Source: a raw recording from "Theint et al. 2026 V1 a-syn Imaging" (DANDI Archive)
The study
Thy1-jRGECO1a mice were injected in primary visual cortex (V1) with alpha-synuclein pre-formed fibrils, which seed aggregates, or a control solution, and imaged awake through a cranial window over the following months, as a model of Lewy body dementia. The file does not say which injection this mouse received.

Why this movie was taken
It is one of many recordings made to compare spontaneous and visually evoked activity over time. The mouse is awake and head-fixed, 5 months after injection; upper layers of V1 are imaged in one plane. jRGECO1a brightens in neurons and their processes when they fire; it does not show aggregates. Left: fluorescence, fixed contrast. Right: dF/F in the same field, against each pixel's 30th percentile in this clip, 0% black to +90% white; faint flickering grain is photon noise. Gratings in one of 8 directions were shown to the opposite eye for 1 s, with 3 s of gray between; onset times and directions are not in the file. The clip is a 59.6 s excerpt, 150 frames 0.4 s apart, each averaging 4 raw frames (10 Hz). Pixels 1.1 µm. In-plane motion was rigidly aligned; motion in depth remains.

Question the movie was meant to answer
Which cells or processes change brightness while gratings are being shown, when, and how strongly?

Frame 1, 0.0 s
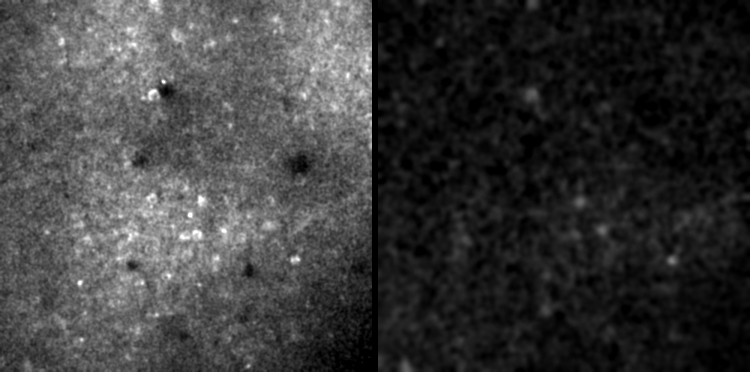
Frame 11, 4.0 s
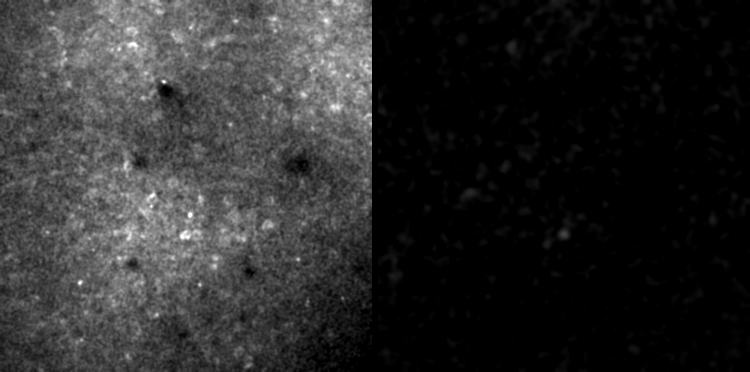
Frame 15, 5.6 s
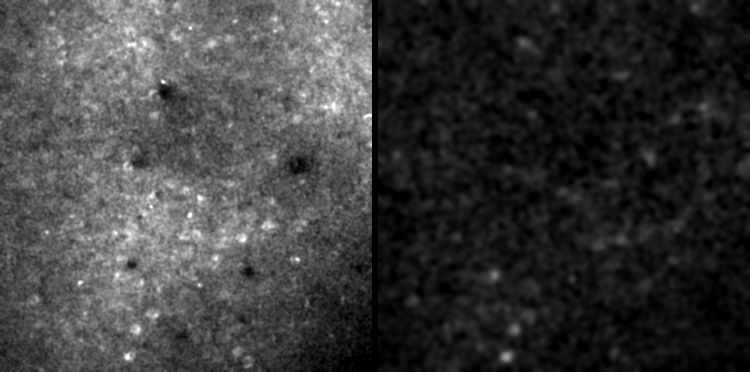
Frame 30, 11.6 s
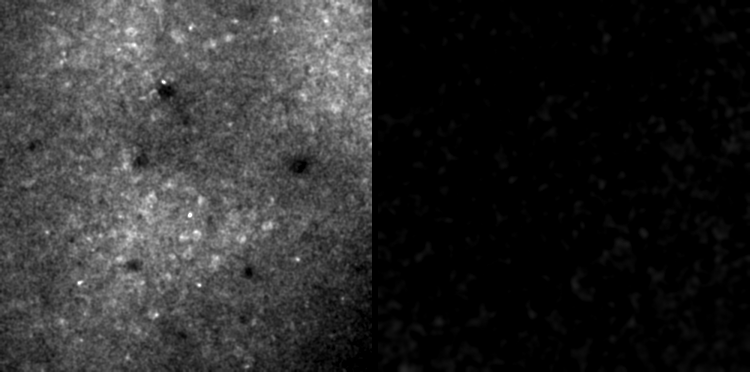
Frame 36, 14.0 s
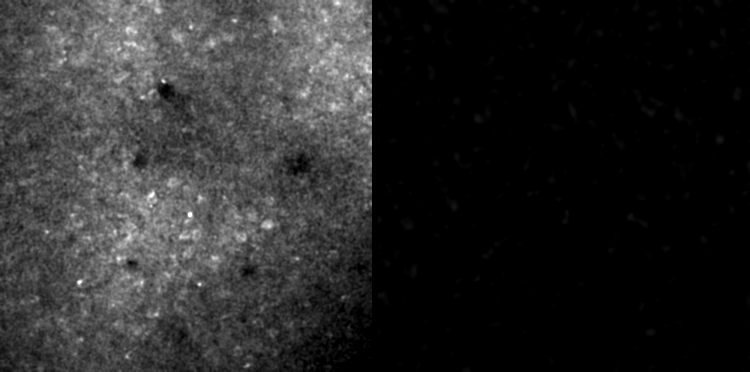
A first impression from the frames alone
A central soma usually fires in the same part of the 4 s cycle as the neuropil rise. The same soma is raised at 10.0, 14.8, 17.6-18.4, 22.0, 33.2-34.8 (saturated 33.6-34.0) and weakly at 54.0-54.4 s. Those events fall about 1.2-2.8 s after a multiple of 4 s, close to the 1.6-3.2 s window in which the neuropil is raised on average. The 0.0-0.4 s event is an exception. The notes listed these events separately and named only the lower-edge soma as a visual candidate. Events in four successive cycles (10-22 s) would suggest broad tuning or slow excitability rather than one preferred direction. The strong events stand far above the mesh, so neuropil bleed-through does not explain them. The cell was picked after the fact from selected frames.

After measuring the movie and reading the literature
Nerve cell fires in step with visual stimulation
One nerve cell in mouse visual cortex brightened mostly in the same part of each 4-second stimulus cycle, as did about a third of the active sites measured in the field, which is the ordinary response expected of visual cortex shown repeated moving gratings.

Real onsets and directions are not in the file, so the decisive test cannot be run; what follows shows timing and infers cause.

Repeated gratings should leave a 4 s rhythm in visual cortex, and they do here. The field-wide signal, mostly neuropil, peaks at a period of 4.07 s and is raised 1.6-3.2 s into each clip cycle. Does one soma follow it?

The soma is real and the reader's times are right. A ring-shaped cell body brightens by 13-53% in ten events, against noise near 4%. Eight of ten peak 1.6-2.8 s into the cycle; those at 0.4 and 44.8 s do not. It responds in 8 of 15 cycles. Three events were missed by the reader, two of which fit the pattern. Clipping makes the 33.6-34.4 s size a lower bound. Frame averaging, alignment and display were the same in all movies, and spontaneous movies show no lock, so processing did not produce it; but a 60 s excerpt gives only ten events.

Alone, the cell is not convincing. Random placement of its events gives p of about 0.025, but q is 0.10 over 50 active sites, p is 0.24 with the largest events only, and 0.21 without the 33-35 s event. The first half alone gives p=0.44.

The population gives the better argument. Seventeen of 50 active sites lock to 4 s, against two or three expected. Three other grating movies agree (23/68, 31/56, and weakly 11/73, which fades to 4/56 with strict events), and two spontaneous movies do not (1/46, 2/98). Shuffling blocks of time jointly for all sites, which preserves shared fluctuations, gives p=0.0003 in all four grating movies and 0.60 and 0.70 in the spontaneous ones. Sham sites lock less than cells (7/68 against 23/50), though slightly above chance, so a little bleed-through remains. This soma is therefore probably (75%) one of many visually driven cells, and not the most strongly locked: twelve sites have smaller p.

Tuning is untested. Four successive responding cycles arise in 40% of shuffles, so slow excitability is not needed, and the order of directions is unknown. So is the injection.

Grating responses in mouse V1 somata, less reliable than neuropil, are well described (PMC5519560), as are tuned responses in this indicator line (PMC6181368). The source paper could not be opened; its record makes evoked activity its subject. The finding is correct in the pixels and ordinary in meaning.

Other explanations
1. Chance clustering of spontaneous firing in one cell picked from many. About 20%. For: q=0.10, p=0.24 at 5 SD, first half p=0.44, p=0.21 without the largest event. Against: many sites in the field are locked, which makes a visual cell likely beforehand.
2. Neuropil bleed-through. About 3%. For: residual r=0.4 with local neuropil; sham sites lock at 7/68 in this movie, above the 5% expected. Against: ring-shaped soma, transients of 13-53% over an annulus that moves a few percent, p=0.025 after regression, cells 23/50 at the same sham threshold.
3. Stimulus-locked motion, depth change, monitor light or processing. About 2%. For: dark vessels carry some of the rhythm; field brightness correlates with frame-to-template match (r=-0.33). Against: shift no more than 0.4 px, template match flat over phase (0.809-0.815), darker regions scale down instead of sharing a constant step, and the spontaneous movies, processed identically, show no lock.
Tuning: broad tuning, orientation selectivity with favourable order, and slow excitability cannot be separated. Four successive responding cycles arise in 40% of shuffles. If directions came in complete blocks of eight, eight responses would need at least three directions; the order is unknown.

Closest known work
Nearest: PMC5519560 (opened in passages): drifting gratings in mouse V1 layer 2/3; neuropil responses are strong and more reliable than nearby somata. Same: neuropil and less reliable somatic responses. Differs: OGB/GCaMP6s, no fibril study, known stimulus times. What is left as new: nothing beyond recovering the stimulus rhythm from files without stimulus labels.
PMC6181368 (opened in passages): Thy1-jRGECO1a mice; subsets of layer 2/3 V1 cells give tuned responses to eight-direction gratings. Differs: anaesthetised, known onsets, no fibril injection.
PMC7092962 (opened in passages): about 50% of superficial layer 2/3 V1 neurons respond to gratings. Differs: known stimuli and measured tuning.
PMC8643497 (abstract opening only): cortical circuit dysfunction after striatal alpha-synuclein seeding; a different question.

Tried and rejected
Repeat of the direction sequence, from population vectors 1-12 cycles apart: none clear; largest positive value in the main movie 0.13. Matching the field to mouse 758's 3- and 6-month movies: correlation peaks only 0.08-0.09. Sham sites at 3 SD gave too few events (3-8 sites), so repeated at 2 SD: 7/68, 5/58, 4/66 and 3/71 in grating movies, 4/63 and 2/66 in spontaneous ones. Median phase concentration over periods was undefined in four movies, including the main one, and was replaced by per-site tests. Some control periods in the main movie also exceed chance slightly (5/50 at 2.8 s, 4/50 at 6.0 s), which the joint shuffle was run to address. Sites were found from bright dF/F maxima and not all were checked to be somata. Absolute onset was not recovered, because the delay between recording start and first grating is unknown.

